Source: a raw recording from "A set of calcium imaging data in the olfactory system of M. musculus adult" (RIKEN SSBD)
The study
In vivo two-photon GCaMP imaging of the adult mouse olfactory system, from sensory neurons to mitral/tufted cells, comparing activity during nasal airflow (natural breathing, artificial sniffing or continuous flow) and during odors at several dilutions.

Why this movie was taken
It is one recording of many in the collection, not chosen for what it shows. A living, tracheotomized mouse expresses GCaMP3 (brighter when calcium rises) in mitral/tufted cells of the olfactory bulb; dendrites in glomeruli are inferred. The odor is carvone, 1:1000 (from the file name). Artificial sniffing, one cycle per 0.6 s, is inferred. Odor times are not recorded; onset near 55 s is only inferred from sampled trials of the series. Both panels show the same 509 x 509 µm field. Left: fluorescence (gray). Right: dF/F against the mean of 48-53 s, blurred: black no change, red +30%, yellow +80%, white +150% or more, blue -25%, cyan -50%. Frames are 0.429 s apart, 3-frame running mean, covering 39.9-77.3 s of 81 s. There is no motion or bleaching correction; sniffs are not resolved, and fast flicker or banding may be aliasing.

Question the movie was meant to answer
Does mitral/tufted cell fluorescence change around the carvone presentation, and if so where, when and in which direction?

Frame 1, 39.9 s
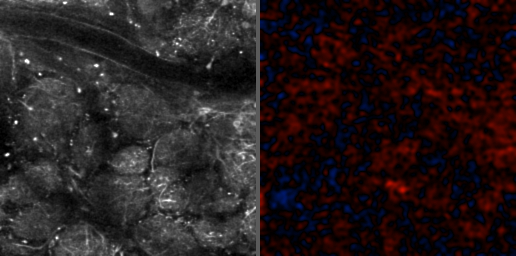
The tissue is the glomerular layer of the mouse olfactory bulb, where sensory axons carrying the same receptor converge on shared glomeruli and release glutamate onto mitral and tufted cell dendrites. GCaMP3 shows these dendrites as rounded, filament-filled tufts separated by darker borders, and a large unlabelled blood vessel crosses above most of them. Because each glomerulus receives one receptor type, an odor normally drives only a subset, while periglomerular and short-axon cells can inhibit others. Airflow alone can also drive sensory neurons mechanically, so these output neurons are probably already receiving sniff-locked input. Carvone will test which glomeruli add excitation to that background and which lose activity.

This frame precedes the inferred odor onset by about 15 s, and the mitral/tufted cells appear to be at rest or only weakly active. The field averages only about 2% above its 48-53 s reference, in a fine mottle that ignores glomerular outlines, as noise or slow bleaching would produce. A small patch where neighbouring glomeruli meet peaks near +25%, and another among the glomeruli farther from the vessel sits slightly below reference. These could be spontaneous or sniff-driven calcium fluctuations, but one frame cannot separate them from motion. No glomerulus is strongly activated as a whole.

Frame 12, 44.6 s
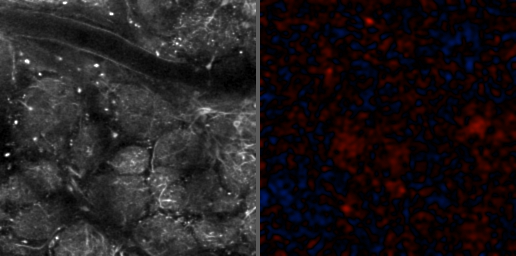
The mitral/tufted cells remain in their pre-odor state, with weak, shifting calcium fluctuations and no sustained activation. The patch where neighbouring glomeruli meet fades from about +25% to +10% within about 2 s. A glomerulus farther from the vessel then stays faintly raised, by some 7-8%, until about 43.3 s and is back near reference by 44.6 s. Now a small patch among the filament-rich dendrites just below the vessel is modestly raised, as are, more faintly, two small adjacent glomeruli, by about 5-7%, while part of the tuft across the vessel sits slightly low.

Some of these changes roughly follow single glomeruli, which hints at shared spontaneous or airflow-driven input to sister cells' dendrites. Their small size means noise, motion or incompletely averaged sniff cycles could also explain them. The field as a whole is still about 2% high at 43.3 s and eases to about 1% by 44.2 s, so slow bleaching or a focus drift remains possible for that part. Any carvone response must exceed this wandering baseline.

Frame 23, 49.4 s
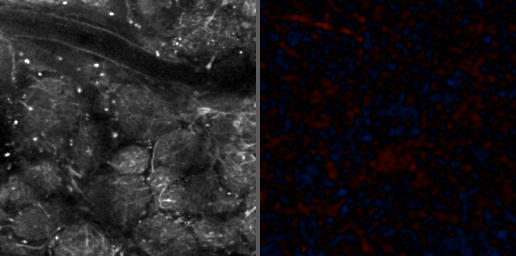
The mitral/tufted cells are still in their pre-odor state, and neighbouring glomeruli fluctuate weakly and separately. The two small adjacent glomeruli that were both slightly raised at 44.6 s diverge within about 2 s: the compact bright one is faintly raised again at 46.3 and 49.4 s, while its neighbour dips modestly below reference by 46.8 s. A larger glomerulus beside them is low at 45.5 s and near reference by 46.3 s. Such differences, roughly following glomerular outlines, suggest local variation in synaptic or airflow-driven input, though incompletely averaged sniffs could also produce them.

Other changes look non-neural. A broad rise far from the vessel at 46.3-46.8 s crosses glomerular borders, and the vessel's upper edge goes from low to high by 49.4 s, probably from slight tissue movement or a change in vessel calibre. The calm at 48.5-49.4 s is partly built in, since these frames belong to the reference period, so it does not show that activity fell.

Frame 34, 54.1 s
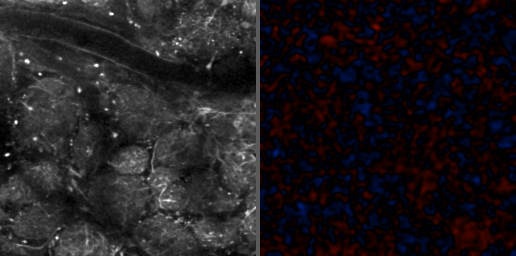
The mitral/tufted cells still show no clear carvone response, as expected if the odor arrives near 55 s. Individual glomeruli keep swinging by a few percent around their baseline. Two neighbours at the side of the field are raised at 51.1 s, then partly dip by 51.9 s. The compact bright glomerulus goes from slightly raised at 49.4 s to slightly low at 51.9 and 53.2 s, then returns near reference. Its swings since the start recur about every 1.5 s, the beat expected when 0.6 s sniffs are sampled every 0.43 s. They therefore most likely report airflow-driven input that rises and falls with each sniff, rather than independent spontaneous events; the tuft across the vessel lacks this rhythm. A broad dip at 50.2 s crosses many glomeruli and is gone by 51.1 s, so focus, motion or sniff aliasing is likelier than inhibition.

The one change to watch is a glomerulus far from the vessel, low at 51.9 s but up by about 3-5% at 53.2 and 54.1 s. It could be early excitation, since odor timing is only inferred, but earlier rises were as large, so persistence and growth must decide.

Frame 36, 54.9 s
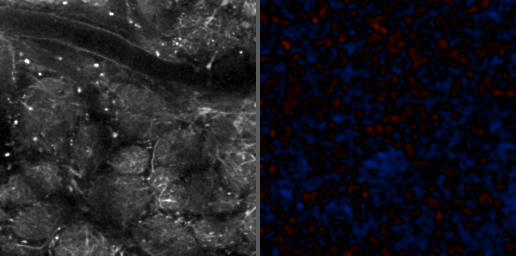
The mitral/tufted cells show no carvone excitation by 54.9 s, and the early candidate has failed the persistence test. The glomerulus far from the vessel loses most of its mild rise by 54.5 s and is slightly below reference by 54.9 s, so that rise was probably another baseline fluctuation.

The compact bright glomerulus instead becomes slightly low, faintly at 54.5 s and more evenly at 54.9 s, by about 6%. Because the dip roughly fills this tuft, its sister dendrites may share a drop in calcium, from weaker sensory drive or from inhibition by periglomerular or short-axon cells. An odor-evoked suppression is possible this close to the inferred onset. However, the dip is less than twice the tuft's usual scatter and falls in step with its recurring 1.5 s swing, and much of the field also drifts slightly low. A sniff-locked trough is therefore the simplest reading. Only a deeper, lasting dip would favor inhibition.

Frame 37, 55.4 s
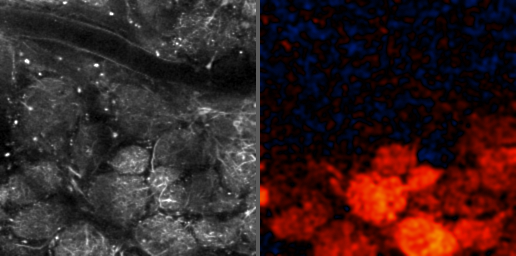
Carvone has probably reached the sensory neurons, and mitral/tufted cells now respond with a fast, widespread calcium rise. Within one frame, several tufts far from the vessel climb well above their earlier fluctuations. The large glomerulus below the compact bright one and another farther from the vessel reach about +35 to +40%, while several neighbours rise less. The signal fills whole tufts and follows their borders, as expected if convergent receptor axons release glutamate onto sister cells' dendrites together, perhaps with spread through dendritic coupling. Motion would not fit this pattern, and two sister trials jump in the same glomeruli at the same time, so the drive is locked to the stimulus.

The compact bright glomerulus reverses to about +20%, so its earlier dip was not lasting inhibition. Part of a neighbouring glomerulus is slightly low, by about 3%, beside these active tufts; lateral inhibition is possible, but the dip is still within baseline flicker. Glomeruli nearer the vessel remain quiet here, though in the sister trials some rise in this same frame. Line-by-line scanning that passed them just before the response is therefore likelier than slower or absent receptor input. Frame averaging also dilutes this first rise.

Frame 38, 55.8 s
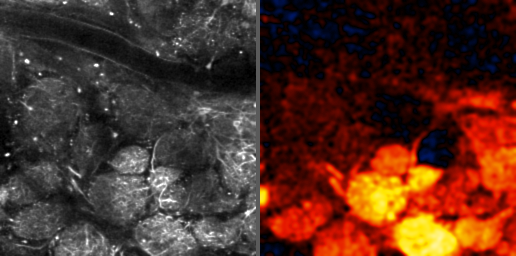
Carvone's excitation of mitral/tufted cells is established, and more tufts now show it. The glomeruli that led at 55.4 s double: the large one below the compact bright glomerulus and its small filament-rich neighbour reach about +70%, and one farther from the vessel about +90%. The compact bright glomerulus rises less, to about +45%. Such an exact doubling is what a three-frame running mean makes of an abrupt step, so sensory drive need not be growing. The ranking probably reflects differences in receptor sensitivity.

Thin processes between glomeruli also brighten, including one curving around a quiet tuft, so calcium is probably rising in dendrites as they spike. The filament-rich dendrites just below the vessel now join in at about +30%, so their earlier quiet reflected scan order rather than tuning. Other near-vessel glomeruli remain weak.

The quiet tuft stays about 3% low while its neighbours climb. That is still small against its flicker, but light spilling from active neighbours would raise its signal, and the same tuft dips in two sister trials. A real loss of drive or inhibition is now more plausible, though persistence is needed.

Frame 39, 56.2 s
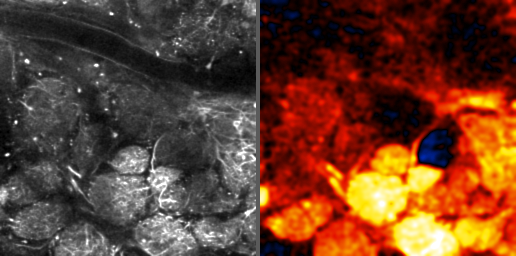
Carvone excitation of mitral/tufted cells reaches its high level, and both sides of the response sharpen. The two leading tufts pass +100%, with spots near +150%, while the compact bright glomerulus stands at about +70%. These values complete the even thirds of a smoothed step, so most tufts were probably switched on within about one scan. Two short processes beside the large leading tuft also approach +100% at their brightest, probably dendrites carrying spikes or synaptic depolarization. Near the vessel, a large glomerulus that was barely above reference rises across its width to about +20%. It may receive weaker sensory drive, although out-of-focus neuropil light could contribute.

The quiet tuft is now low across nearly its whole area, by about 8% on average and 10-15% at its lowest, with borders that match its outline. That exceeds its flicker of 1-2%, so suppression is much likelier. Its dendrites have probably lost tonic, airflow-driven calcium. Periglomerular or short-axon inhibition could do this, but in other mouse recordings suppressed mitral/tufted tufts usually lose glutamate input too, pointing to reduced sensory or local excitatory drive [PMC8059884]. Another glomerulus nearer the vessel stays close to reference, so the loss is selective.

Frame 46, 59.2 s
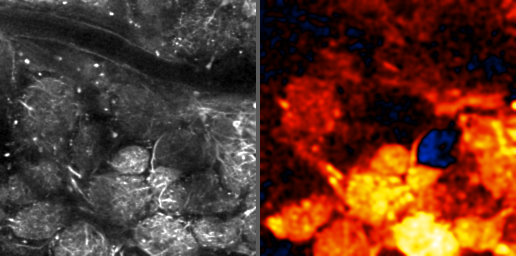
Carvone excitation of the mitral/tufted cells peaks near 56.7-57.1 s, then eases at a rate that differs between glomeruli. The leading tuft farther from the vessel stays above +100%, whereas the large one below the compact bright glomerulus sags from about +115% to +73%, and the filament-rich dendrites just below the vessel lose about 60% of their rise. A tuft at the field edge is the most transient: it tops +90%, falls to about +18% by 58.4 s and is at reference by 59.2 s. Its near-complete loss within 3 s, while others hold, rules out a general fall in odor delivery as the sole cause. Sensory adaptation, presynaptic inhibition or local feedback inhibition could differ between glomeruli, none directly visible here.

The large near-vessel glomerulus holds about +20-25% while the tissue around it dims, so its own dendrites are probably weakly driven; out-of-focus light alone is less likely.

The suppressed tuft stays about 6-11% low across its area for 3 s while its excited neighbours weaken. Its suppression is therefore sustained, and tonic inhibition or a lasting loss of sensory drive fits better than a brief sniff-linked dip.

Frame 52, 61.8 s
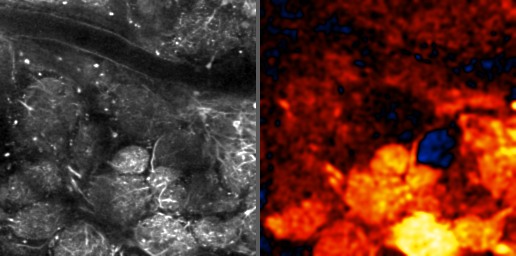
Carvone excitation of the mitral/tufted cells keeps narrowing, and each glomerulus follows its own time course. The large near-vessel glomerulus holds its weak rise until 59.7 s, then loses about a third of it by 60.5 s and stands only faintly above surrounding tissue at 61.8 s, at about +14%. A strand running from it toward the paired processes fades at about the same time, so it may carry its dendrites. Its sensory drive was probably weak, so modest adaptation or presynaptic inhibition could shrink the response.

The large tuft below the compact bright glomerulus declines from about +70% to +50%, while the compact one holds near +60% and overtakes it, so the early ranking was not fixed. The leading tuft stays above +100%, which argues against bleaching or a general fall in odor delivery as the sole cause. The edge tuft does more than adapt: it slips about 5% below its pre-odor level while odor is probably still present, as if its airflow-driven input were now reduced or inhibited.

The suppressed tuft remains about 9% low with the same outline. Its loss of calcium does not track the fading of its excited neighbours, consistent with sustained inhibition or reduced sensory input.

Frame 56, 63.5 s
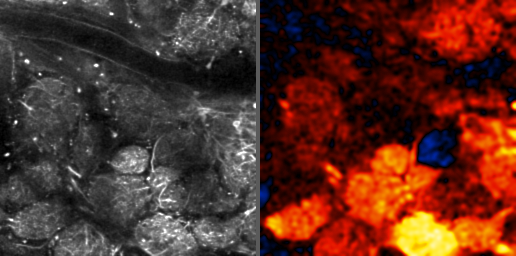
Carvone's effect on the mitral/tufted cells is no longer only fading: a late calcium rise joins the decline. The tuft across the vessel, already at about +10% at 61.8 s, climbs steadily to about +28% by 63.5 s. The rise fills its rounded territory while the vessel edge stays low. A moderately active glomerulus at the field's far side brightens too, from about +35% to +45%, whereas the large near-vessel glomerulus stays flat near +15%.

Meanwhile, a neighbour of that brightening glomerulus weakens and the compact and large tufts ease slightly, so a uniform focus or brightness change is unlikely. The tuft across the vessel has no sniff-paced flicker, and its rise is smooth over 2 s, so sniff aliasing does not explain it. In two sister trials the same tuft rises at quite different times, or only weakly, so this burst is not tightly locked to the stimulus. Slowly recruited input, release from inhibition or spontaneous firing in its own circuit could produce it.

The suppressed tuft stays about 10% low and the leading tuft near +100%, so neither shares this shift.

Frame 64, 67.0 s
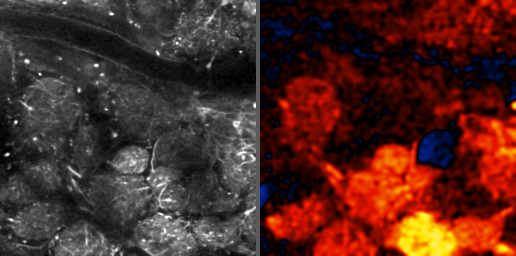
Most carvone-driven mitral/tufted cells hold or slowly lose their response, and the late rise proves transient. The tuft across the vessel stays near +28% until about 64.0 s, then falls to about +15% by 66.1-66.6 s, where it levels off. The far-side glomerulus that brightened with it drops to about +25%, so lasting recruitment of sensory input is unlikely. A passing change in drive, inhibition or spontaneous firing fits better.

The large near-vessel glomerulus edges up instead, from about +12% at 64.8 s to +17% at 66.6-67.0 s, and fills its outline. Weak input near threshold could let its response return when local inhibition eases, but the change is only a few percent.

The compact tuft stays stronger than the large one, at about +46% against +37% by 67.0 s, and the leading tuft slips to about +80% after holding near +85-90%, consistent with slow adaptation. Small dips and rises every 1.5 s ride on these plateaus, so each sniff is probably still delivering odor. The suppressed tuft stays 7-9% low; no general return to baseline marks odor removal yet.

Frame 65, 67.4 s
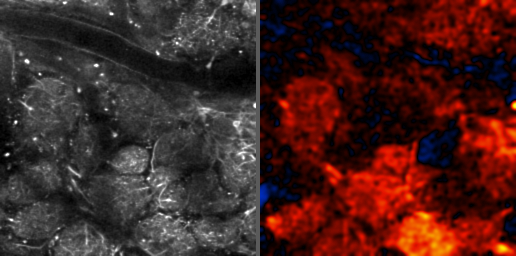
Carvone's drive to the mitral/tufted cells is probably now being withdrawn, because the excited tufts drop together instead of each easing at its own pace. Within one frame the leading tuft falls from about +80% to +46%, a larger step than its slow slide over the preceding seconds. The compact and large tufts both slip to about +25%, the leading tuft's neighbour halves to +20%, and the far-side glomerulus also weakens. This shared timing fits falling receptor input at odor offset better than separate adaptation. Calcium clearance and GCaMP3's slow decay would leave the residual signal, and the running mean softens the step.

The suppressed tuft keeps its outline but becomes patchier and less low, from about 8% to 5%, as if its inhibition or lost sensory drive were beginning to recover. That shift is small, but its direction argues against simple dimming. The large near-vessel glomerulus barely changes, at about +15%, so offset still needs confirmation from a continued return toward baseline.

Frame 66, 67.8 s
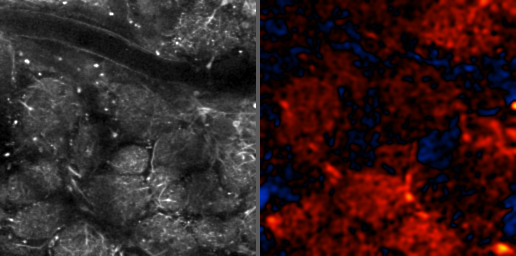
Excitation of the mitral/tufted cells keeps collapsing, which strengthens the case that carvone is being withdrawn. The leading tuft more than halves again to about +19%, having lost most of its response in about 1 s after easing only slowly for 10 s. The compact glomerulus drops faster than its large neighbour, to about +7% against +17%, so compact, the stronger of the two through the late plateau, is now the weaker. The far-side glomerulus weakens too, and the large near-vessel one now joins in, falling to about +9%. Receptor input is probably ending, with calcium clearance and GCaMP3 decay setting the tail. One bright process beside the large tuft does not follow, staying above +50%.

The tuft across the vessel stays flat at about +15% through the collapse, so the field is not simply dimming. Its activity is not falling with carvone's main drive, and no new rise marks the offset.

The suppressed tuft is about 5% low, roughly half its earlier depth, and continuous again. Its inhibition or lost drive appears to be lifting over the same second in which its neighbours' excitation falls.

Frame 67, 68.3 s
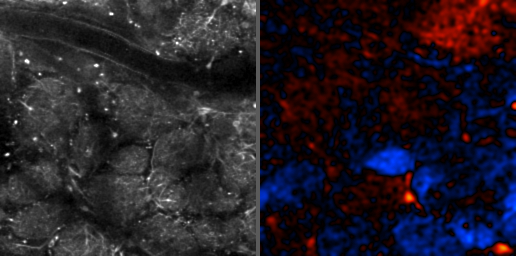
Many mitral/tufted tufts now overshoot their baseline, so carvone's end probably leaves some with less calcium than before the odor. The compact bright glomerulus reverses across its whole area, from about +7% to 20-25% low, far deeper than its pre-odor dips of about 6%. The small filament-rich tuft falls about 14% and the former leading tuft about 9% below reference, whereas the large tuft stays slightly raised. Adapted sensory neurons giving weaker airflow-driven input, lingering periglomerular inhibition or reduced dendritic firing could produce this; in other work, glomerular habituation after prolonged odor arose mainly in the sensory neurons [PMC4585128]. The same tufts dip this way in two sister trials, which makes a chance focus shift unlikely.

The tuft suppressed during carvone moves the opposite way, to about 4% low, and its outline largely disappears, so its inhibition or loss of drive is lifting. The tuft across the vessel holds near +15%. One bright process beside the large tuft brightens to above +60% while the tuft around it falls to baseline, so it is probably firing anew rather than clearing calcium slowly.

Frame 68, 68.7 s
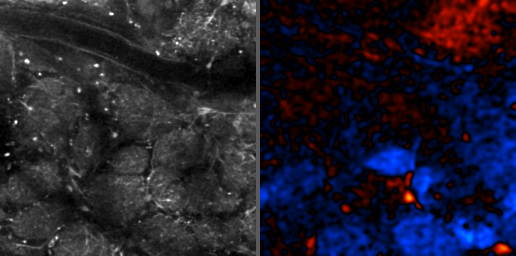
The overshoot below baseline persists and spreads, so carvone's end has probably left many mitral/tufted dendrites with less calcium than their pre-odor, airflow-driven level. The compact glomerulus stays about 22% low across its outline, its small filament-rich neighbour deepens to about 19%, the former leading tuft to 16% and the tuft beside it to 22%. Adapted receptor input or lingering inhibition still fits. Glomeruli at the field's side also dip by about 11%; the running mean makes these two frames only partly independent.

The large tuft is now near reference, while the process at its edge climbs further to nearly +70%. A rise after its surroundings have fallen cannot be slow calcium clearance; that process probably belongs to a cell driven to fire when the odor ends. The dendrite curving along the formerly suppressed tuft turns low, but the tuft itself is at baseline, completing its recovery from suppression.

The tuft across the vessel is unchanged at about +15%, which argues against uniform dimming but shows no response to offset.

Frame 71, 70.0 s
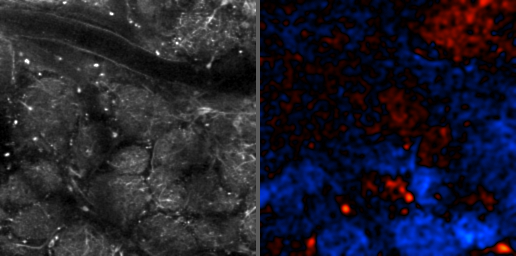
The tuft suppressed during carvone now rebounds slightly: its mitral/tufted dendrites go from reference at 68.7 s to about +4-5% by 69.1 s and hold there to 70.0 s. This rise fills much of the tuft's earlier suppressed outline. It is only two to three times the tuft's flicker, but the same overshoot follows the odor in two sister trials. Release from periglomerular or short-axon inhibition, post-inhibitory firing or stronger airflow-driven input could cause it.

The excited tufts' undershoot no longer moves together. The compact glomerulus recovers from about 22% low to 9% low by 70.0 s, whereas its small filament-rich neighbour and the former leading tuft stay 16-17% low. Different recovery times fit glomerulus-specific receptor adaptation or inhibition better than a focus shift.

The large tuft's bright process now falls to about +50%, so its post-odor firing is ending. A separate compact profile, about the size of a cell body, at the tuft's far border has risen from about +12% to +36% since 68.3 s. In other work, some cells around glomeruli fire at odor offset [PMC3578271]. The tuft across the vessel begins to fall, to about +10%.

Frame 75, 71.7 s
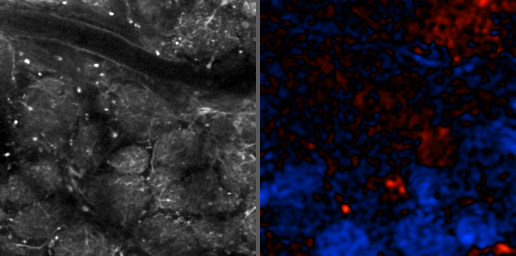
After carvone, the mitral/tufted cells are settling back toward their pre-odor state at glomerulus-specific rates. The compact glomerulus, about 9% low at 70.0 s, is near reference by 70.4-70.9 s and stays there, so its undershoot lasted only 2-3 s. Its small filament-rich neighbour recovers only partly, to about 10% low, while tufts farther from the vessel remain 12-15% low. Prolonged receptor adaptation or lingering inhibition could explain these slower recoveries.

The tuft suppressed during carvone holds its rebound at about +4-7%, filling its outline while the dendrite beside it is no longer low. This persistence favors altered inhibition or sensory drive over a brief post-inhibitory burst. The large near-vessel glomerulus that carvone excited is back at reference, and the tuft across the vessel keeps falling, to about +7%.

The large tuft's bright process loses its signal by about 70.9 s, ending its brief burst at odor offset. The cell-sized profile at the tuft's far border instead reaches about +50%, so offset firing differs in timing between cells. A neighbouring cluster of processes also stays near +35%, perhaps through continued local firing.

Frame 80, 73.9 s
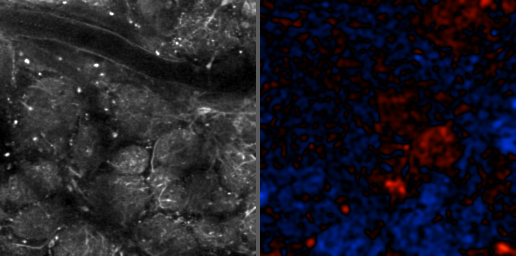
The mitral/tufted tuft suppressed during carvone keeps its modest rebound while many undershoots shrink. Its signal wavers between about +4 and +9%, low at 73.0 s and high at 72.1, 73.4 and 73.9 s, rather than stepping up. These swings recur about every 1.5 s, the beat expected from 0.6 s sniffs at this frame rate, so its dendrites are probably following airflow again. A rebound still present about 6 s after the odor's probable end is too long for a brief post-inhibitory burst. Altered airflow-driven input or reduced periglomerular inhibition fits better. The dendrite curving beside it, low after odor offset, is now slightly raised.

One tuft far from the vessel recovers quickly from its undershoot, from about 15% low to 5% low by 73.9 s. Another stays about 14% low until 73.0 s and eases to about 9%, supporting glomerulus-specific recovery. The tuft across the vessel has settled to about +4%. The cell-sized profile that brightened after offset is now fading, at about +20%. The cluster at the large tuft's edge remains above +30%, as a flat plateau rather than a decay, so slow clearance is unlikely.

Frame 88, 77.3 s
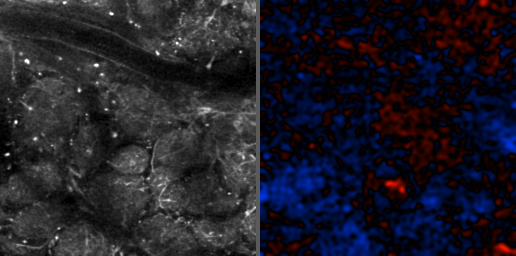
The mitral/tufted cells are mostly near their pre-odor calcium level about 10 s after carvone's probable end, with a few glomeruli still displaced. The tuft suppressed during carvone keeps a small rebound, reaching about +10% at 75.1 and 76.4-76.9 s, dipping to +6% at 76.0 s and ending patchy near +4%. These swings keep the 1.5 s beat of undersampled sniffs, and they are somewhat larger than before the odor and about twice as large as during it. Carvone therefore probably lowered both this tuft's tonic calcium and its airflow-driven modulation, and both came back slightly stronger.

The last clear undershoots are a tuft far from the vessel, about 10% low until 76.0 s and 8% low now, and the edge tuft that adapted fastest, still about 15% low. Slow recovery of receptor drive or fading inhibition fits both. A side glomerulus also stays about 10% low.

The cluster beside the large tuft holds near +30% almost unchanged, and it does so in two sister trials. The small lateral shift of the tissue would change it by only a few percent, so continued firing, or bright dendrites moved slightly in depth, remain possible.

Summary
Sensory axons sharing a receptor excite mitral/tufted dendrites in one glomerulus, while periglomerular and short-axon cells can restrain them; GCaMP3 reports the resulting calcium. From 39.9 to 54.9 s some tufts flickered by a few percent at the 1.5 s beat expected from undersampled 0.6 s sniffs, so airflow probably drove them. At 55.4 s carvone probably reached the nose, and calcium stepped up in many tufts far from the vessel; three-frame averaging spreads this step to 56.2 s. The response peaked near 56.7-57.1 s, with leading tufts at +115 to +130%. One neighbouring tuft instead fell 8-10% from 56.2 s and stayed low for about 11 s. Excited tufts then declined at different rates, and one at the field edge fell from above +90% to below baseline by 60 s. The tuft across the vessel rose late, to +28% at 63.5 s, then eased to +15%. From 67.4 s the main responses collapsed together, probably at odor offset. By 68.3-68.7 s several excited tufts were 10-22% below baseline, while the suppressed tuft recovered, then rose 4-10%. By 77.3 s most were near baseline.

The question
Yes: mitral/tufted fluorescence changes in both directions. Excitation covers many glomeruli far from the vessel and the dendrites just below it, begins at 55.4 s, is sustained at 63.5 s and collapses at 67.4-68.3 s. One tuft is clearly suppressed from 56.2 to about 67.8 s (seen at 63.5 s), and some excited tufts undershoot at 68.3 s. Other glomeruli nearer the vessel respond weakly, not at all, or late.

The movie answers clearly where, when and in which direction the main responses occur. Two sister trials repeat the onset time, map, suppression, collapse and undershoot, so these are locked to the stimulus rather than to chance drift. Attribution to carvone itself stays partial, because odor timing is inferred and no blank was available. The late rise across the vessel is not locked: it peaked near 67 s in one sister trial and stayed near 10% in the other.

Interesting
1. One tuft is suppressed beside strongly excited neighbours, and its loss does not shrink as they adapt. Its sniff-paced swing also falls, from about 1.6 to 0.9%, then reaches 2.2% afterwards, with the same order in both sister trials. This could be inhibition of tonic activity, or carvone reducing its own receptor input; other work finds such suppression mostly with reduced glutamate input [PMC8059884]. I am confident of the suppression, not its cause. Imaging sensory axon terminals in the same glomerulus, then blocking GABA receptors locally, would separate these.

2. The compact glomerulus swings from excited to about 22% low at offset and recovers by 70.9 s, while a tuft farther away is still 10% low at 76 s. Recovery may depend on receptor adaptation or lingering inhibition. I am fairly sure, because sister trials repeat it. Varying odor duration and airflow, with blank trials, would test it.

3. Two small profiles beside the large tuft brighten after offset: a process peaks near +70% at 69.1 s, and a cell-sized spot climbs from about +12% to +50% by 70.9-71.7 s, then fades by 76 s. All three trials show both, so I am moderately confident of offset firing, as described in cells around glomeruli [PMC3578271]; their cell type is unknown. Odors of different duration and cell labelling would test it.

